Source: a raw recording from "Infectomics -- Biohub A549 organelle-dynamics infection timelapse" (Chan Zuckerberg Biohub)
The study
Live A549 human lung adenocarcinoma cells carrying fluorescent reporters were filmed in 3D on Mantis, a combined label-free and light-sheet microscope. Wells were uninfected (B2, no virus or vehicle added), dengue-infected (B3, MOI 5) or Zika-infected (B4, MOI 5), with 81 fields each.

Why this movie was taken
It is one of the many uninfected control fields from well B2, collected for comparison with the infected wells; it was not chosen for any event. Left panel: fluorescence, green = CAAX-mScarlet (plasma membrane), magenta = H2B-IFP (nucleus). Right panel: label-free phase of the same field, one plane. There are 11 frames, 120 min apart, from 5 h to 25 h after the other wells were infected (taking the archive's 'hours post perturbation' as the first frame); 0.260 µm per pixel. Fluorescence is a projection that may not span the whole cell depth, reduced in size, with gamma 0.7 and fixed contrast; the brightest parts can saturate. Bleaching, drift and focus are not corrected. Events shorter than 2 h can be missed, and fields of one well can overlap.

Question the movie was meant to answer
How do the shape, position, number, membrane and nuclei of cells without virus behave over these 20 h, as a baseline for the infected wells?

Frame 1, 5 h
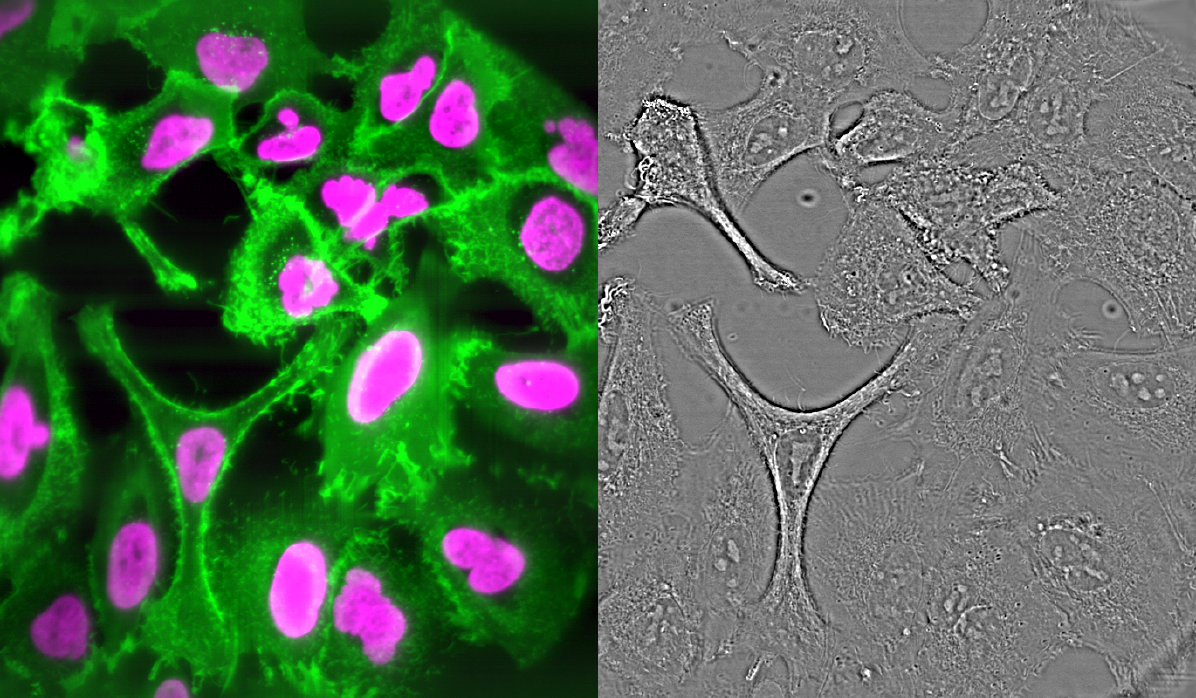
These are A549 lung adenocarcinoma cells, an epithelial line that spreads on its substrate, crawls and divides roughly once a day in ordinary culture. CAAX-mScarlet carries a lipid-anchored tail that holds it mainly on the inner face of the plasma membrane, so it outlines edges, protrusions and some internal vesicles; H2B-IFP sits in nucleosomes and reports chromatin. With no virus here, the experiment asks how much movement, shape change, division, death and nuclear irregularity these cells show by themselves.

At 5 h the cells form an incomplete monolayer, with about twenty nuclei and open substrate between neighbours. Most cells are broad and thin, and phase shows nucleoli in several nuclei. One cell bordering the central gap stretches into three arms with smoothly concave edges, as expected when actomyosin contracts between a few adhesions. A thicker cell extends a long process into the same gap, and fine membrane threads near the lobed cells are probably filopodia or retraction fibres.

Nuclei already vary: many are smooth ovals, but several are lobed, and one curls around a paler centre where membrane-marker puncta, probably endosomal or Golgi, cluster nearby. Earlier faulty mitoses or nuclear folding could explain this; infection cannot. I see no clear condensed mitotic plate.

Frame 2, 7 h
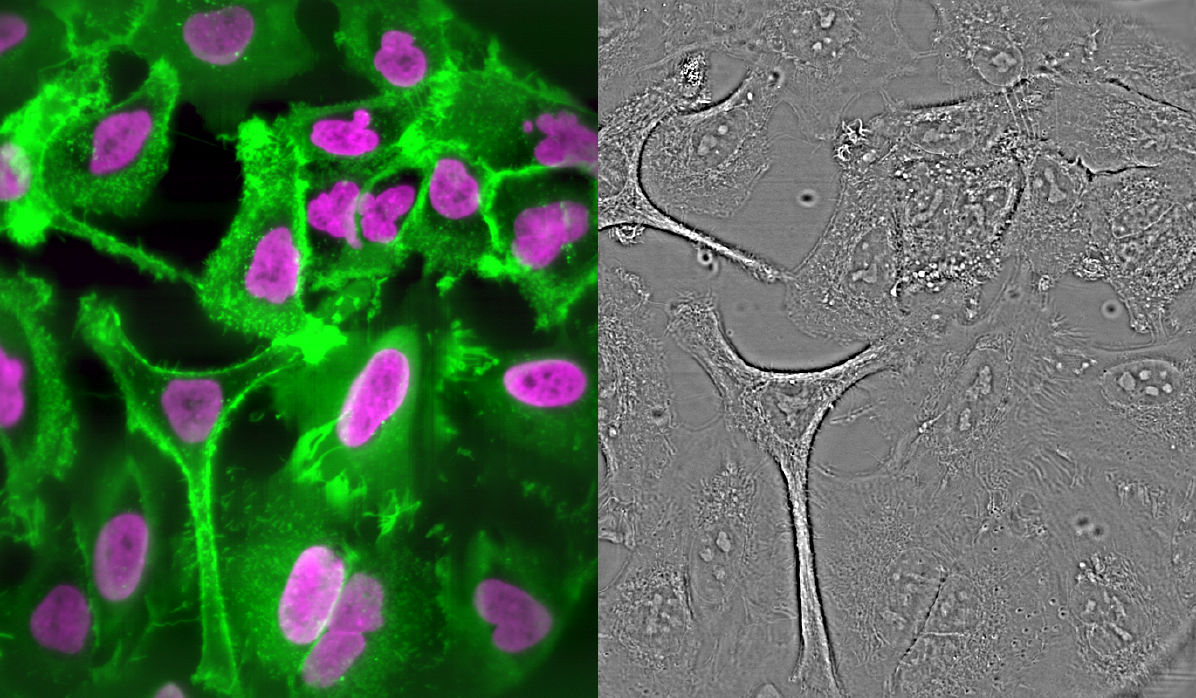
The cells around the central gap are crawling and changing shape, with no division or death visible. In the three-armed cell, the nucleus has moved from the narrow stem up to the junction of the arms, leaving a longer, thinner tail. It went from an oval to a broad, rounded triangle, as expected if the stem had been squeezing it; actomyosin pulling against anchored arms probably moved it. The thicker cell's body shifted away from the gap while its process now reaches the neighbour across it, so the process probably lengthened mainly by staying anchored as the body moved off.

If I have tracked it correctly, the curled nucleus in that neighbour has lost its pale centre and filled out, which favours reversible indentation over fixed damage. The small bud on another nucleus persists. The ragged cell with lobed nuclei has spread flatter; two nuclei now seem to share one outline, possibly a binucleate cell. Weaker H2B signal probably reflects bleaching or focus.

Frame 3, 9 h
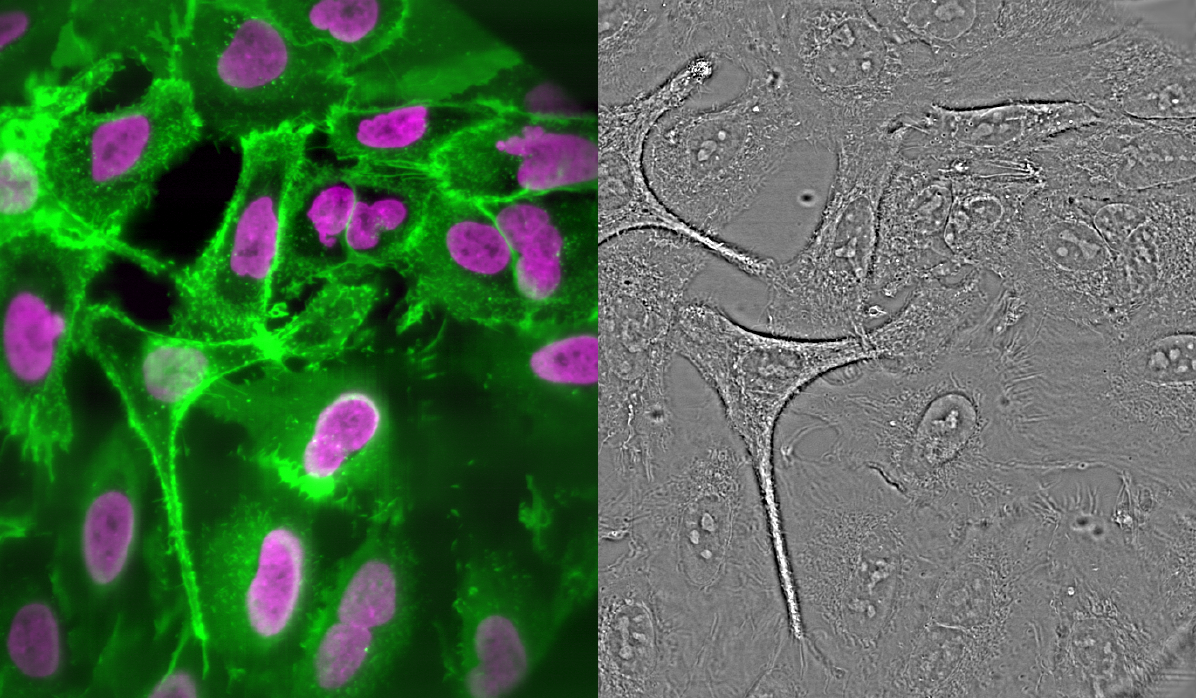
The three-armed cell is pulling in its rear while its front broadens and its neighbours narrow the central gap. Its tail is thinner and its thick end has drawn back, leaving a fine thread that is probably a retraction fibre; the tip adhesion may be failing under actomyosin tension. Its nucleus has rounded from a triangle, consistent with squeezing by the stem having eased. Paler H2B and overlying CAAX signal there could mean a thicker cell body, or a different projection depth.

The neighbour to its right now has a waisted nucleus where a smooth oval was, with membrane-marker puncta at the waist. Nucleoli remain visible in phase, so this is interphase deformation, not division. Below, two overlapping nuclei have separated as their cells slid apart. The bud on the nucleus above the lobed pair is no longer evident.

A membrane line now separates that lobed pair, weakening my binucleate reading; two closely apposed cells are more likely. No mitosis or death is visible.

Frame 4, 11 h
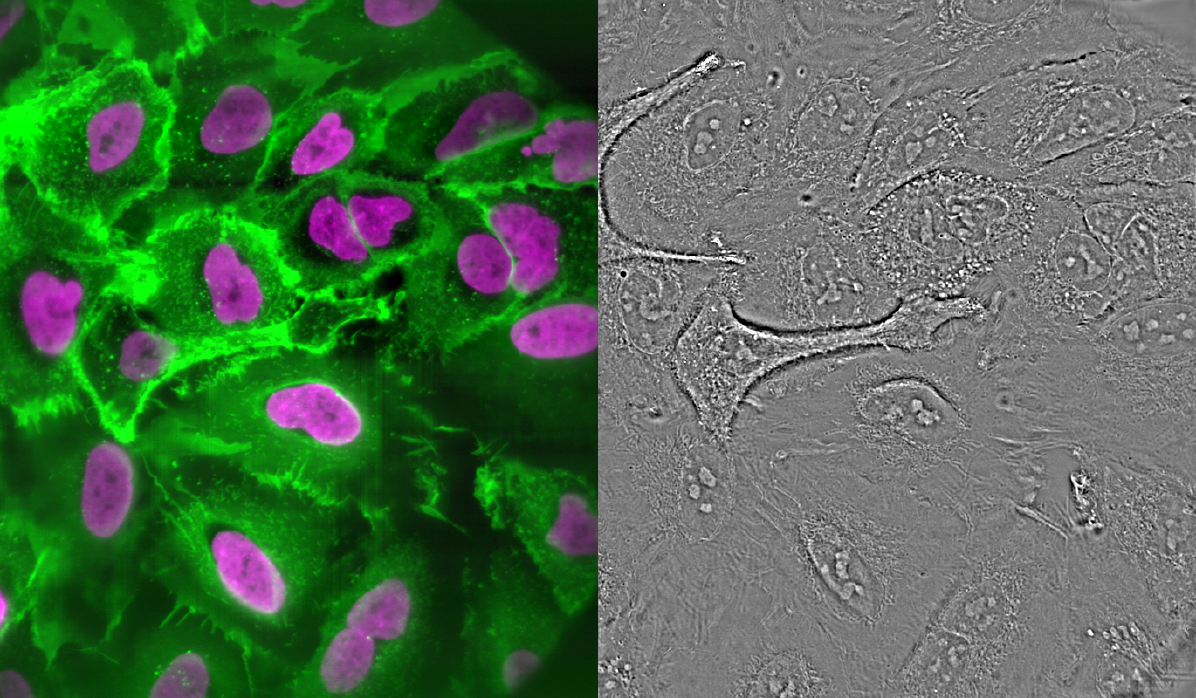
The three-armed cell has released its rear: within two hours the long tail has collapsed to a short point just below the cell body, while the opposite arm still reaches across its neighbours. The tip adhesion probably gave way and actomyosin recoil pulled the membrane in, completing the retraction suspected at 9 h. Its nucleus has moved toward the left side of the body and looks smaller in outline, consistent with a less spread, thicker cell, though projection depth could contribute.

The central gap is now nearly closed. The cell that bordered it has broadened from a narrow column into a wide, ruffled sheet, so spreading and crawling, without visible division, covered the substrate.

Nuclei reshape alongside: the waisted nucleus is now a broader bean, supporting reversible indentation, while the left neighbour's small bulge has become a distinct lobe. The lobed pair stays separated by a membrane line, although phase shows one shared granular body, leaving a deep membrane fold in a binucleate cell possible. No mitosis or death is visible.

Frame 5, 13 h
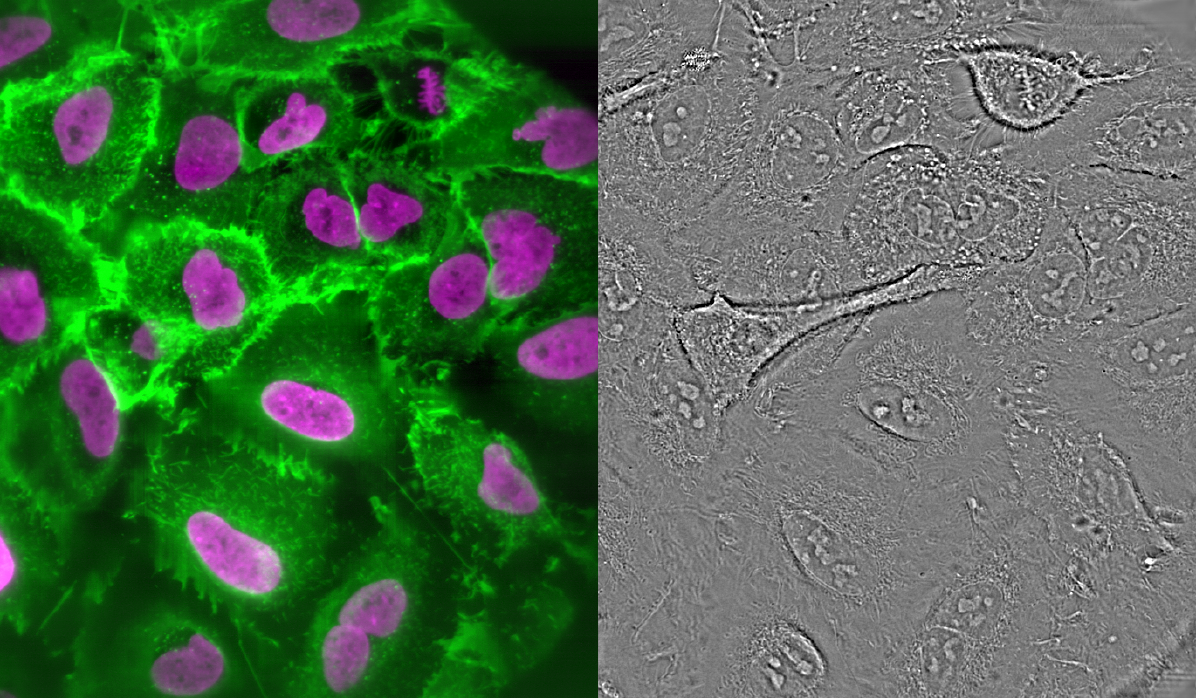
A cell at the upper right has entered mitosis, the first clear division in this movie. Its H2B has condensed into a narrow, ragged bar, and phase shows a compact, refractile body tethered by thin processes. This fits a late prometaphase or metaphase plate seen edge-on, with spindle microtubules probably aligning the chromosomes while the cortex contracts and the cell partly detaches. It is probably the cell whose long, pale interphase nucleus lay there at 11 h; that nucleus is gone.

The three-armed cell keeps its compact body and long arm, but its nucleus now appears as a small, faint wedge under overlying CAAX. A thick body only partly captured by the projection explains this better than pyknosis, which should make chromatin brighter.

The formerly waisted nucleus is now a smooth oval, strengthening the case for reversible indentation, while a nucleus above the lobed pair has grown a distinct bud. At the lower right, one cell has crawled inward and spread into open substrate.

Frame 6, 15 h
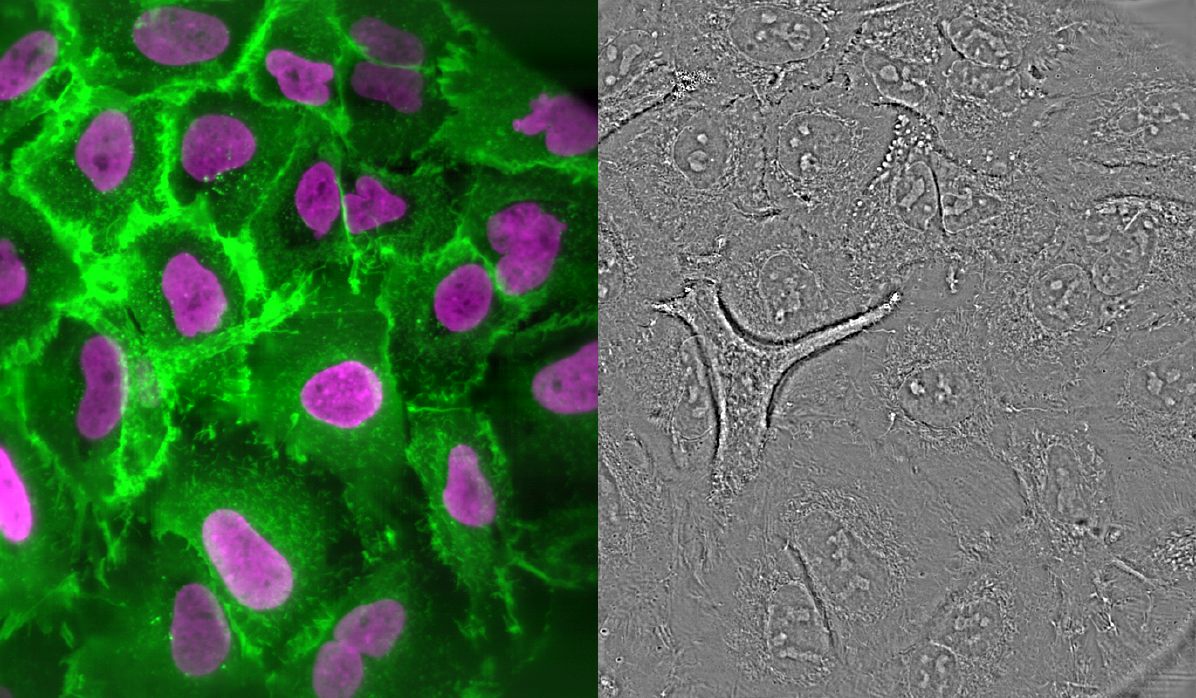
The mitotic cell has completed chromosome segregation and its daughters have returned to interphase. Two pale oval nuclei now lie where its plate was, with a membrane line between them, and phase shows nucleoli in flattened bodies instead of one refractile cell. Anaphase, furrowing, nuclear envelope reassembly and respreading therefore fit within two hours; final abscission cannot be judged. The daughters lie stacked along the former plate's long axis, so either the spindle rotated before anaphase or the daughters shifted as they respread.

The three-armed cell has pushed a broad, ruffled arm back toward where its tail collapsed, while its long arm has shortened. The 11 h retraction therefore did not commit it to one direction; actin-driven protrusion probably switched sides. Its very faint H2B patch has moved toward the new arm, and the active cell body argues against death.

The membrane boundary between the lobed pair now shows in phase too, favouring two cells. Below the closed gap, a bright nucleus has rounded and become speckled, but persistent nucleoli give no clear sign of mitosis.

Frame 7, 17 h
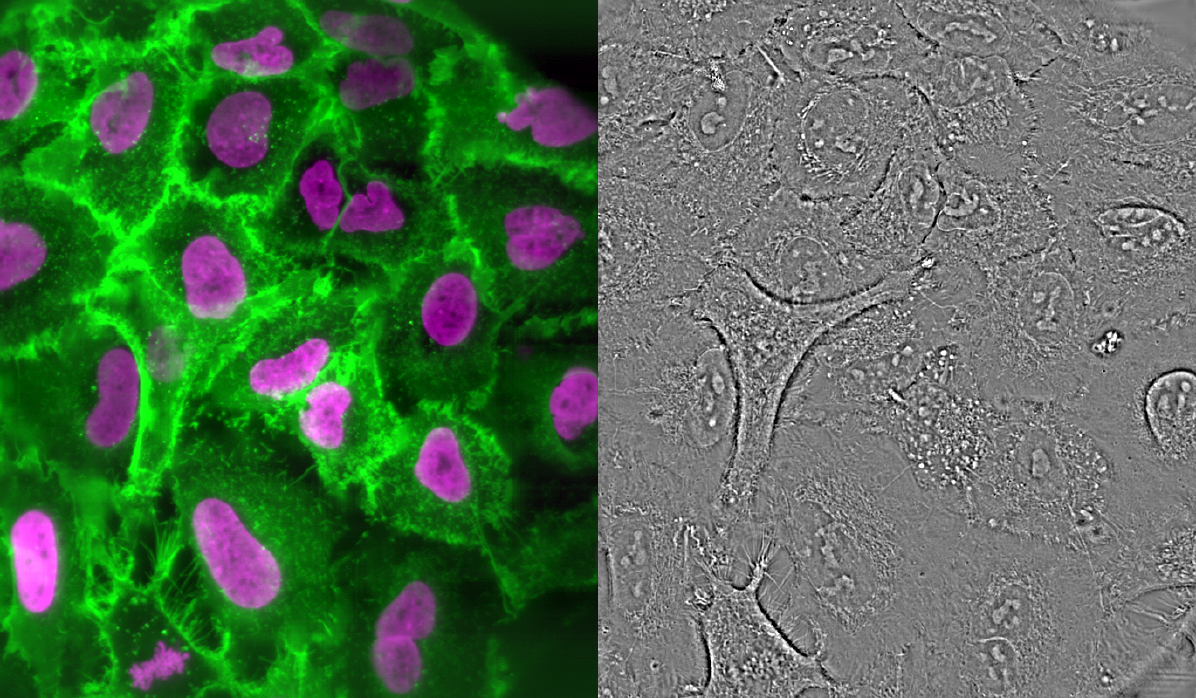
The speckled cell below the closed gap has divided: two bright, bean-shaped nuclei, each smaller than the one at 15 h, now lie side by side with strong CAAX signal between them. Their indented shape suits early G1, when chromatin has decondensed but the nuclei are still expanding; the lower daughter is still granular and compact in phase. The 15 h speckling, which I read as no clear sign of mitosis, was therefore probably chromatin beginning to condense in late G2 or early prophase.

A second cell, at the lower left, is now in mitosis. Its smooth oval nucleus has become a ragged, condensed H2B mass, probably prometaphase or early metaphase. Its contracting body has concave edges and trails a fan of membrane threads, probably retraction fibres that hold it to the substrate.

The three-armed cell has lengthened its new lower arm and kept its long one. Its nucleus now shows as a faint but intact oval, further weakening pyknosis.

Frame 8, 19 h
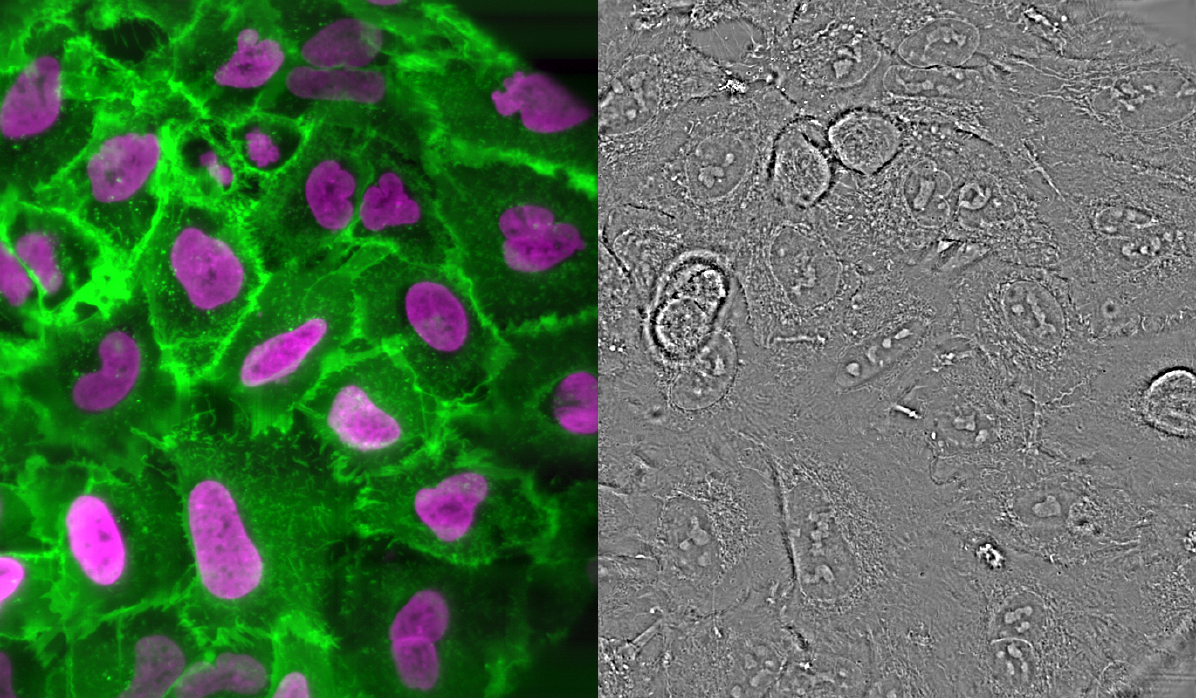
Four cells have passed through or reached division, although one lacks chromatin evidence. The lower-left mitotic cell has probably finished: two pale nuclei lie where its condensed H2B was, and phase shows nucleoli in flat bodies, so exit and respreading again fit within two hours. Above the central cells, one with a large round nucleus at 17 h has become two apposed, refractile bodies with small H2B patches, probably daughters in telophase or early G1 that have not yet respread. At the left edge, a broad nucleus has given way to two narrower ones lying parallel, with a new CAAX-mScarlet line between them; these are probably daughters too, their mitosis having fallen between frames.

The three-armed cell has lost both arms and become a tight, refractile body with intense CAAX signal, crossed by a curved boundary that splits it into two lobes. This fits mitotic rounding and late cytokinesis; its H2B is not captured, probably because the body is tall, so division remains probable. The bean-shaped nucleus beside it now curls more sharply, so the arm's withdrawal did not straighten it.

The 17 h daughters have moved apart, from about 16 to 27 µm between nuclear centres, and their nucleoli are clear in phase, as interphase resumes.

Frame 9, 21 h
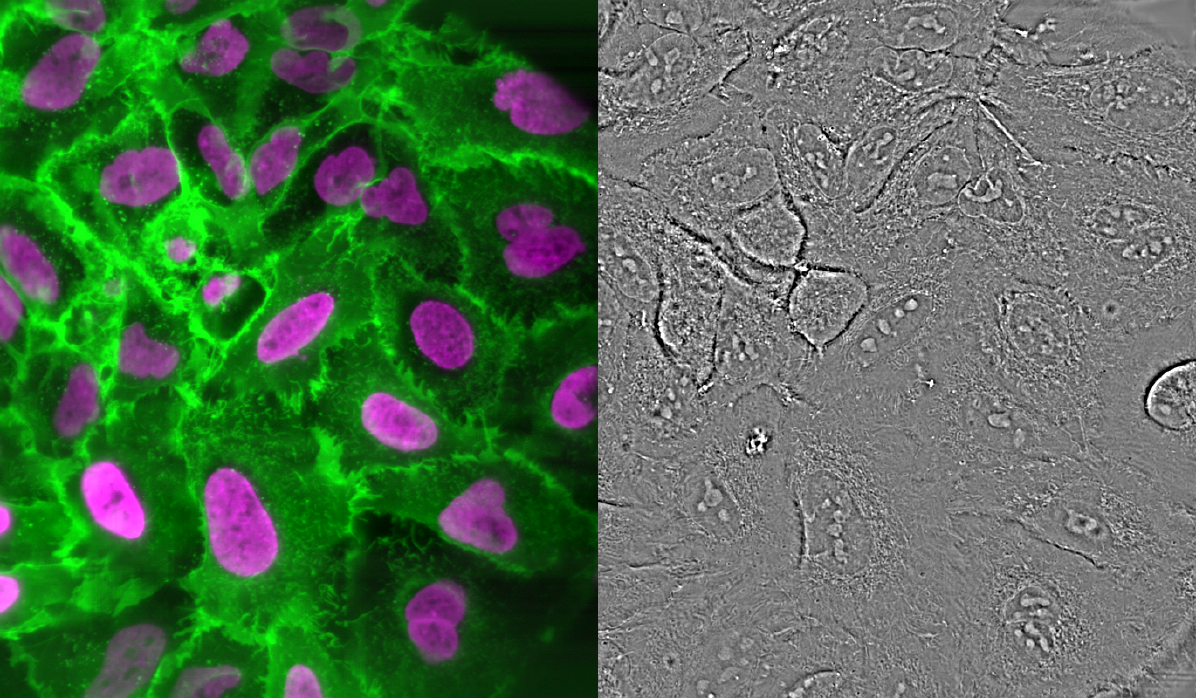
Two cells have probably divided in this interval, and the refractile pair seen at 19 h has respread. The pair above the central cells now has oval nuclei and nucleoli in flattened bodies, confirming that they were newly formed daughters. Just below, the cell with a large, smooth nucleus at 19 h has been replaced by two thick, dark-edged bodies, each with a small H2B patch. They are probably daughters in telophase or early G1, so mitotic entry and chromosome segregation probably fit within two hours. The projection may miss part of their chromatin.

The sharply curled nucleus has also gone. In its place are two notched nuclei, each about 0.7 times its area, with nucleoli in flat cytoplasm. That fits a division of this neighbour, although I saw no mitotic figure. The former three-armed cell has loosened into a ridged body lying between these two nuclei, and it keeps very faint H2B patches of its own. The flat nuclei therefore probably do not belong to it, and whether it divided at 19 h stays open.

The 17 h daughters have fuller, smoother oval nuclei, as expected when nuclei expand in G1.

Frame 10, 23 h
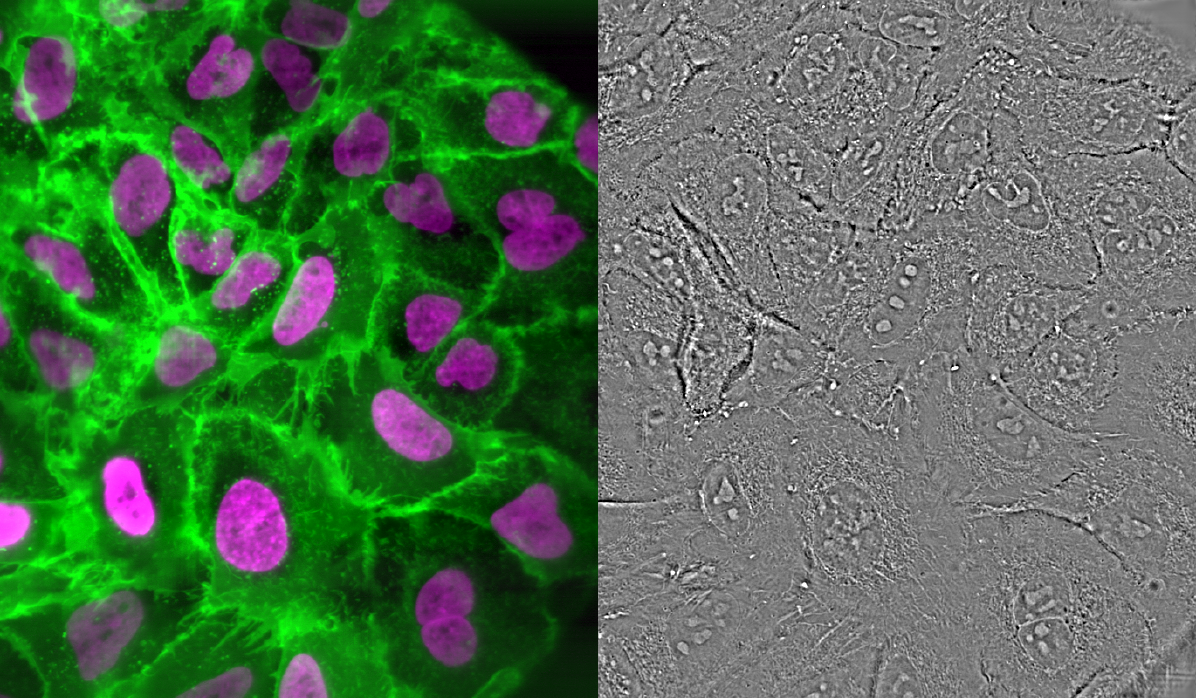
Two new divisions and one respreading account for most of this interval's change. The pair of thick bodies near the centre has respread: full-sized but indented nuclei have replaced their small H2B patches, and phase shows flat cytoplasm. This confirms they were daughters re-entering interphase, and their chromatin had been undersampled at 21 h. CAAX-mScarlet puncta cluster along the indentations, probably Golgi or endosomal membranes; a compact Golgi is typical of G1 in other human cells (PMC7290758).

To their right, another cell has divided within two hours: its smooth oval nucleus is gone, and two smaller, irregular nuclei sit side by side in granular bodies, consistent with early G1. At the upper right edge, the large nucleus that carried a cluster of small buds has been replaced by a compact one about two thirds its area. A second nucleus now lies beside it, across a new membrane line with a refractile knot, probably a midbody. The buds are gone, as expected if mitosis rebuilt the nuclear envelope. Both mitoses fell between frames.

The large nucleus below the centre has become rounder and more coarsely speckled, but late G2 is only possible while nucleoli persist.

The former three-armed cell's region remains ridged with only a trace of H2B, so division there stays unproven. The lobed pair has moved apart, from about 15 to 21 µm between centres, with membrane between, which favours two cells over one binucleate cell. No death is visible.

